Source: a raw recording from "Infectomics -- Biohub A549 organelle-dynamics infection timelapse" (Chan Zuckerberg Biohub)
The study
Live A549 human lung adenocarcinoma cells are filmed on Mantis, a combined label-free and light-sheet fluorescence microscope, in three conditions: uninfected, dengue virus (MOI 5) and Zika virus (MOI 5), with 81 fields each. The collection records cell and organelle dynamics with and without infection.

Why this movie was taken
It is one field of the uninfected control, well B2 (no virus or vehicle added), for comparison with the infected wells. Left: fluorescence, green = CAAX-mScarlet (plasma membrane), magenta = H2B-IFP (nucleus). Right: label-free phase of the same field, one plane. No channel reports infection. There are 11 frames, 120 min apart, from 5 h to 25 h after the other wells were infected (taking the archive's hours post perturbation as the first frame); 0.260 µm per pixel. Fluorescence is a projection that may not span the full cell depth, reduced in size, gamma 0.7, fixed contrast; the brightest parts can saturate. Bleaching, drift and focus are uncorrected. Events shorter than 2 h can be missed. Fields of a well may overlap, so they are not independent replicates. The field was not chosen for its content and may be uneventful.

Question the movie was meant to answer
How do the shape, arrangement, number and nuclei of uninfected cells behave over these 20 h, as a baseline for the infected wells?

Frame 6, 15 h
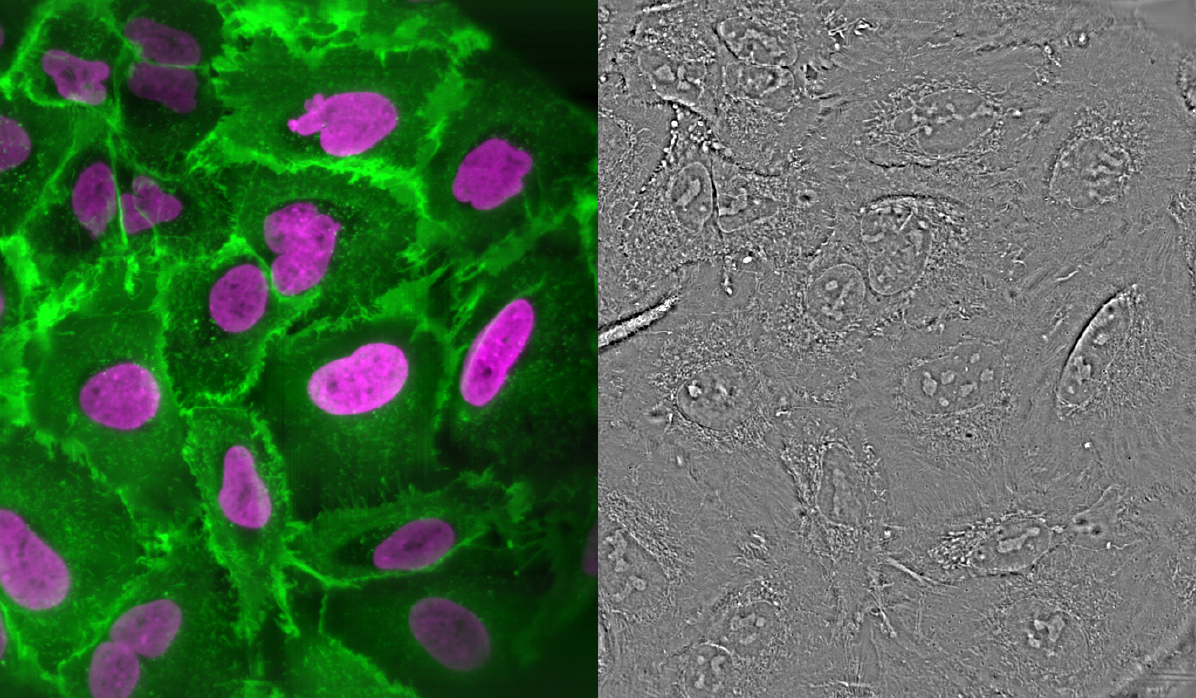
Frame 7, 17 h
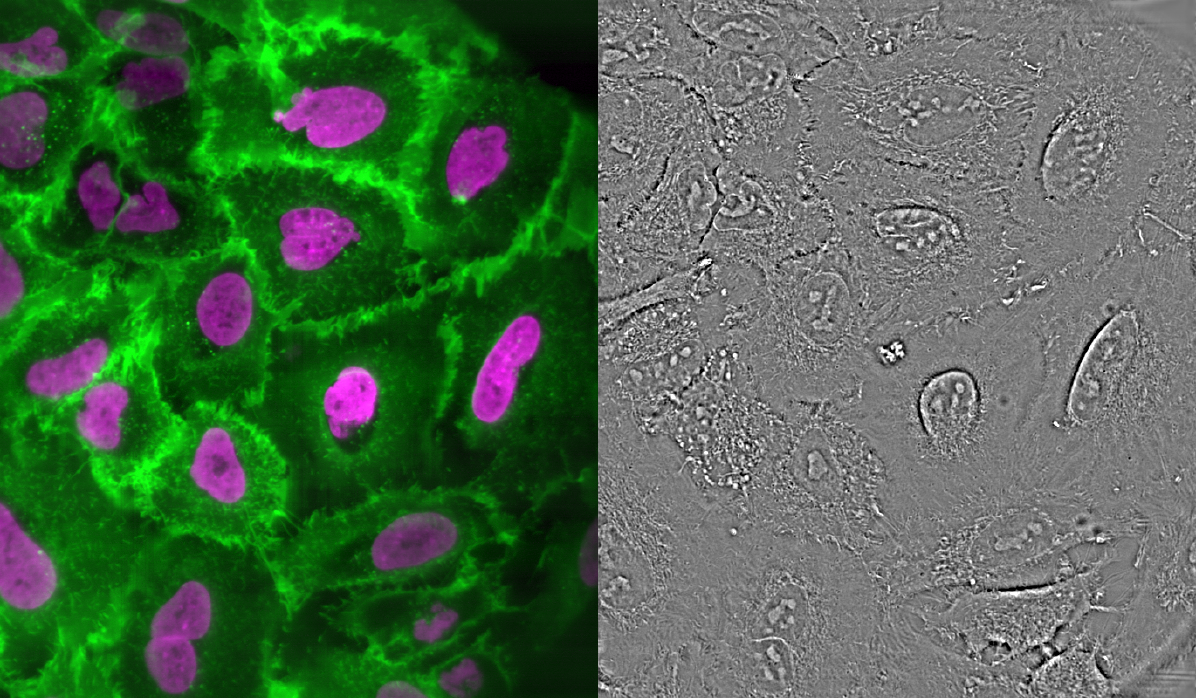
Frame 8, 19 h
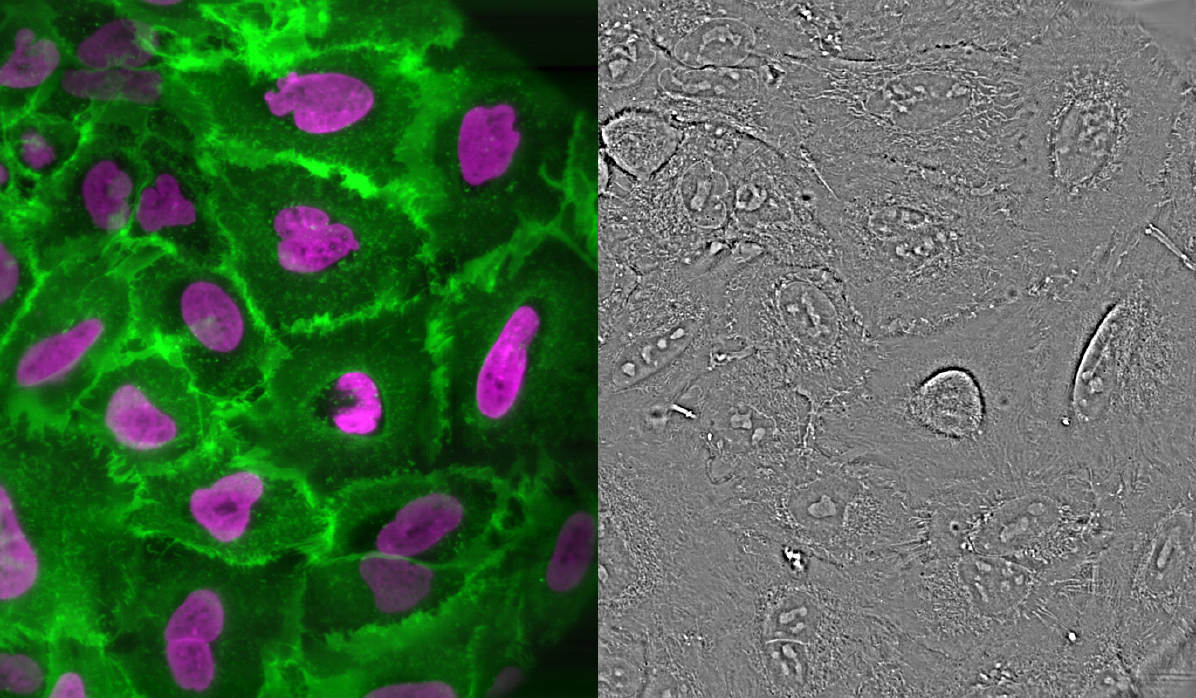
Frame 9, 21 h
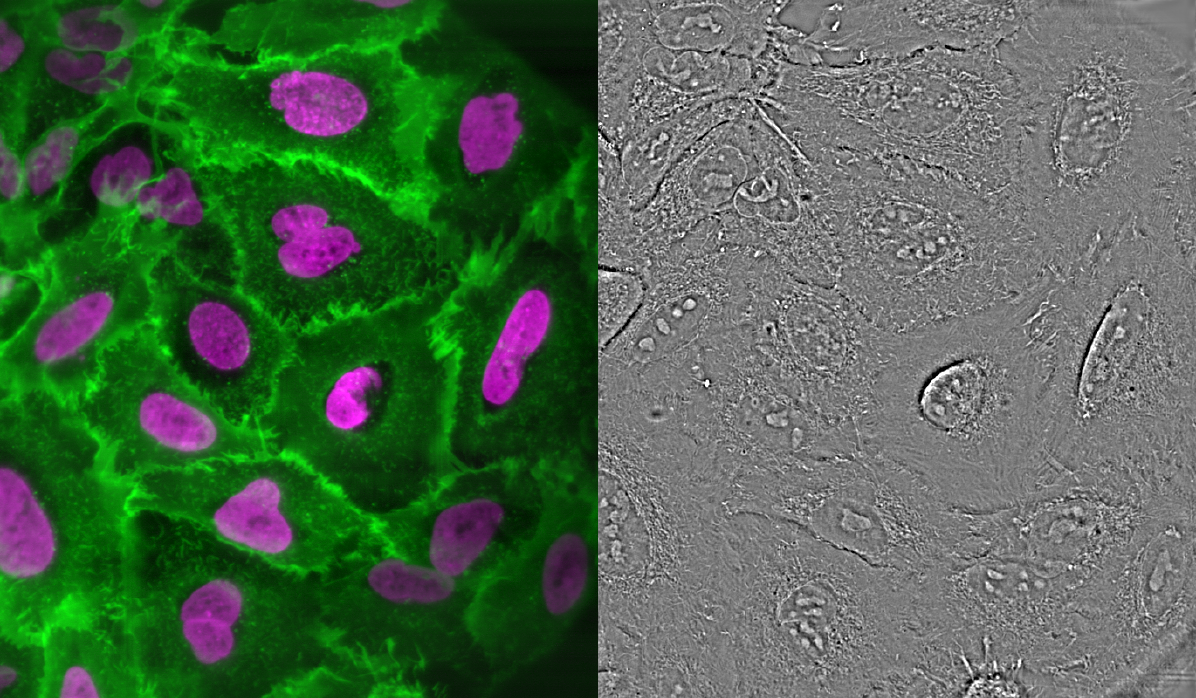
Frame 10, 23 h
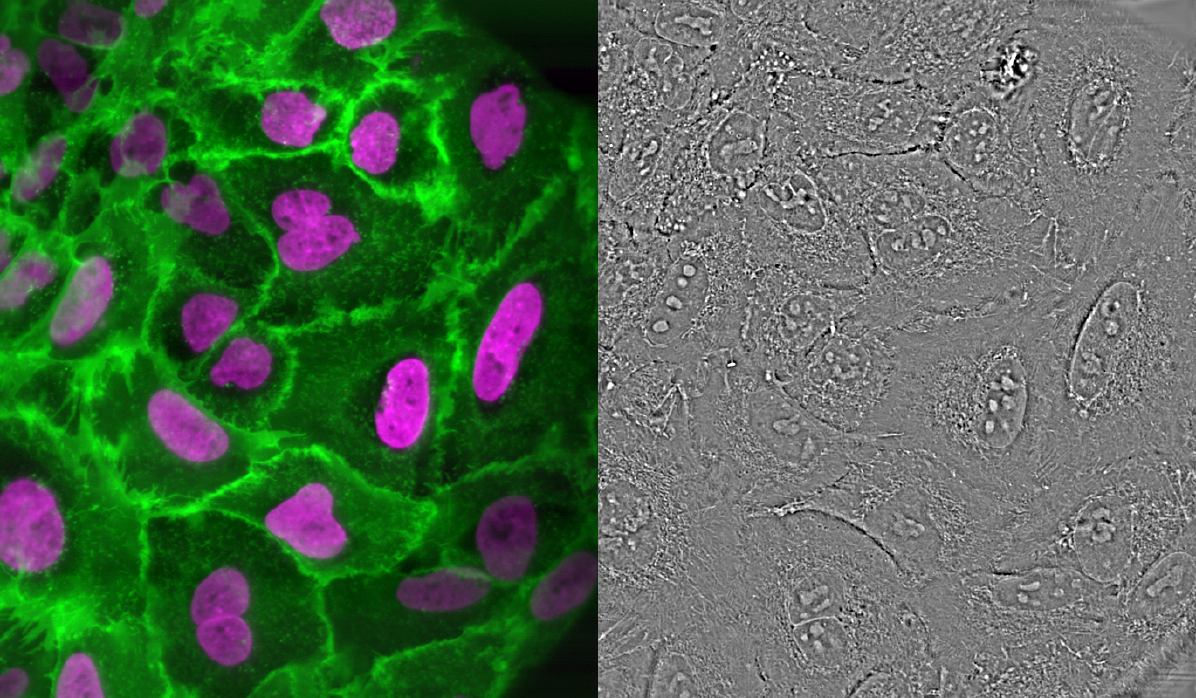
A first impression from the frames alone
Nuclear hollow that changes sides and refills, inside a rounder phase outline. Frames show a compact nucleus at 17 h, an H2B crescent at 19 h, the H2B-poor side reversed at 21 h, and a nearly full oval at 23 h. The cell stays spread and does not divide. At 19 h phase shows a rounder, sharply edged body that seems larger than the H2B crescent. Two readings follow. A perinuclear mass may press into a soft nucleus from outside, or chromatin may withdraw to one side inside a nuclear envelope that keeps its outline. The notes considered indentation but not chromatin retraction. A nucleus tilted partly out of the projected depth is a third option.

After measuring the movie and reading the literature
A nuclear hollow follows grainy cytoplasm around
In one uninfected lung cancer cell the projected outline of the nucleus shrank to less than half its area and carried a hollow that changed sides over about four hours, each time facing a grainy patch of cytoplasm, before largely filling in; a second uninfected cell showed a similar hollow without the large shrinkage, and what pushes on the nucleus was not tested.

What would settle the cause could not be run: there is no z-stack, lamin, centrosome or Golgi marker. The cause is therefore inferred.

The hollow itself is seen. In one uninfected cell the nucleus grows to 354 µm² at 15 h, then covers 180, 139 and 142 µm² at 17, 19 and 21 h, and about 255 µm² from 23 h. Its concavity faces down, then left, then right, with only shallow dents later. The cell stays spread and does not divide. Summed H2B falls only because area does, so chromatin loss is not shown.

The main clue to its nature is direction. Outside the nuclear hull, the grainy side in phase lies within 32 degrees of the hollow in 7 of 7 frames from two chosen cells, five of them deep hollows; other concave nuclei align within 45 degrees in 17-50% per movie. At 17 and 21 h nucleoli stay within H2B, and granules fill the hollow. At 23 and 25 h a similar granular, CAAX-dark zone lies outside the nearly full nucleus on the dented side.

Several measurements do not help or run against this. At 17-21 h CAAX level and phase texture hardly distinguish hollow from nuclear core, and puncta do so only slightly. The CAAX-dark side misses the hollow by 78 and 56 degrees at 17 and 19 h. At 19 h, when the hollow is deepest, no nucleoli are in the phase plane, and faint H2B remains in the hollow.

A partial projection could thus have produced some of the depth at 19 h, and part of the small area. I give true indentation about 68%, projection about 22%, and chromatin retraction inside an intact envelope about 5%. Whether the grainy mass pushes, or the nucleus folds around it, is untested. The rounder phase outline clearly exceeds H2B only at 19 h.

Among five other movies, one uninfected cell gives a clear second hollow, at 17-19 h. It loses little area, is round at 21 h and is followed by two daughter-like nuclei at 23 h. A late-G2 setting is thus suggested by one cell of two and not by the other. A kidney-shaped nucleus in a Zika field is a weaker match. No rate follows.

No paper accompanies the record. The nearest paper opened, PMC13751303, reports transient deformations on the centrosome side after DNA damage; inward pre-mitotic deformation and vimentin at concavities are also known. What is left is a striking example in one cell, partly echoed in a second, of a known kind of deformation.

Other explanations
1. Projection: the nucleus tilts or lifts partly out of the projected depth, which could make or exaggerate both the hollow and the small area. About 22% as main cause. For: known partial projection, no nucleoli in plane and residual H2B 0.052 at 19 h, streaky hollow edges. Against: at 17 and 21 h the convex H2B edge agrees with phase and nucleoli are in plane; the hollow faces grain in 7 of 7 frames. The z-stack test was not possible.
2. Chromatin retracting inside an intact envelope: about 5%. For: at 19 h phase edge and CAAX-dark body exceed H2B; CAAX level in the hollow equals that of the core at 17-21 h. Against: granules rather than smooth nucleoplasm in the hollow at 17 and 21 h; a similar zone is outside the refilled nucleus at 23-25 h. No lamin contour exists to exclude it.
3. Dying cell, light-sheet streak/occlusion or field-edge cut: together about 5%. A field-corner cut does occur (field_B_2_005000), but this cell is away from the corner and its nucleus re-expands.
Separate question, cell-cycle context: late G2 or a failed entry to mitosis, about 20%. For: nuclear area grew beforehand, and 1 of 2 cells was followed by two daughter-like nuclei (mitosis itself not seen). Against: the main cell, 1 of 2, did not divide by 25 h; nucleoli persist and no condensed chromosomes were seen. No cell-cycle marker.

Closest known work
Nearest: PMC13751303 (opened passages): live RPE-1 cells after cisplatin show transient local nuclear deformations concentrated on the centrosome side, driven by microtubules once the vimentin cage is displaced. Same: reversible deformation on the side of a juxtanuclear structure. Differs: DNA damage, other cell line, marked centrosomes. Left as new: only the description of a deep, side-changing hollow over hours in untreated A549, in 1 cell with large area loss and 1 without.
PMC10338514 (opened passages): HeLa nuclei make inward, first reversible, fluctuations in late G2 and prophase; early ones arise away from centrosomes, later wide ones partly from centrosome pushing. The main cell here does not divide.
PMC11647624 (opened passages): vimentin accumulates at nuclear concavities in MDA-MB-231 and is largely required for TGFβ-induced misshapen nuclei in A549; no time course in the passages read.
PMC6590062 (opened passages): vimentin rings and knots deform nuclei early in spreading and vanish within 6-12 h.
PMC7290758 (opened passages): Golgi compact in G1, encircling the nucleus in G2; no indentation in the passages read.
PMC7262599 (abstract only): separated centrosomes congress under the flat nucleus near prophase.

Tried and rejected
Summed H2B as a test of chromatin loss: unusable, the sum follows area while the mean is constant. CAAX level, phase texture and puncta as tests of hollow against nuclear core: do not separate them well at 17-21 h. CAAX-dark direction outside the hull: within 5-20 degrees in 5 of 7 frames, but 78 and 56 degrees off in two of the three deep-hollow frames of the main cell, possibly from bright nearby membrane. Automated search for area loss and low solidity: hits included divisions, tracking errors, lobed nuclei and field-edge cuts, so candidates, not a rate. Grain alignment in other concave nuclei: 17-50% per movie within 45 degrees (chance 25%; 43% in the main movie), so alignment is not guaranteed by the method but is weakly common; the 7 of 7 come from two cells chosen for their hollows.

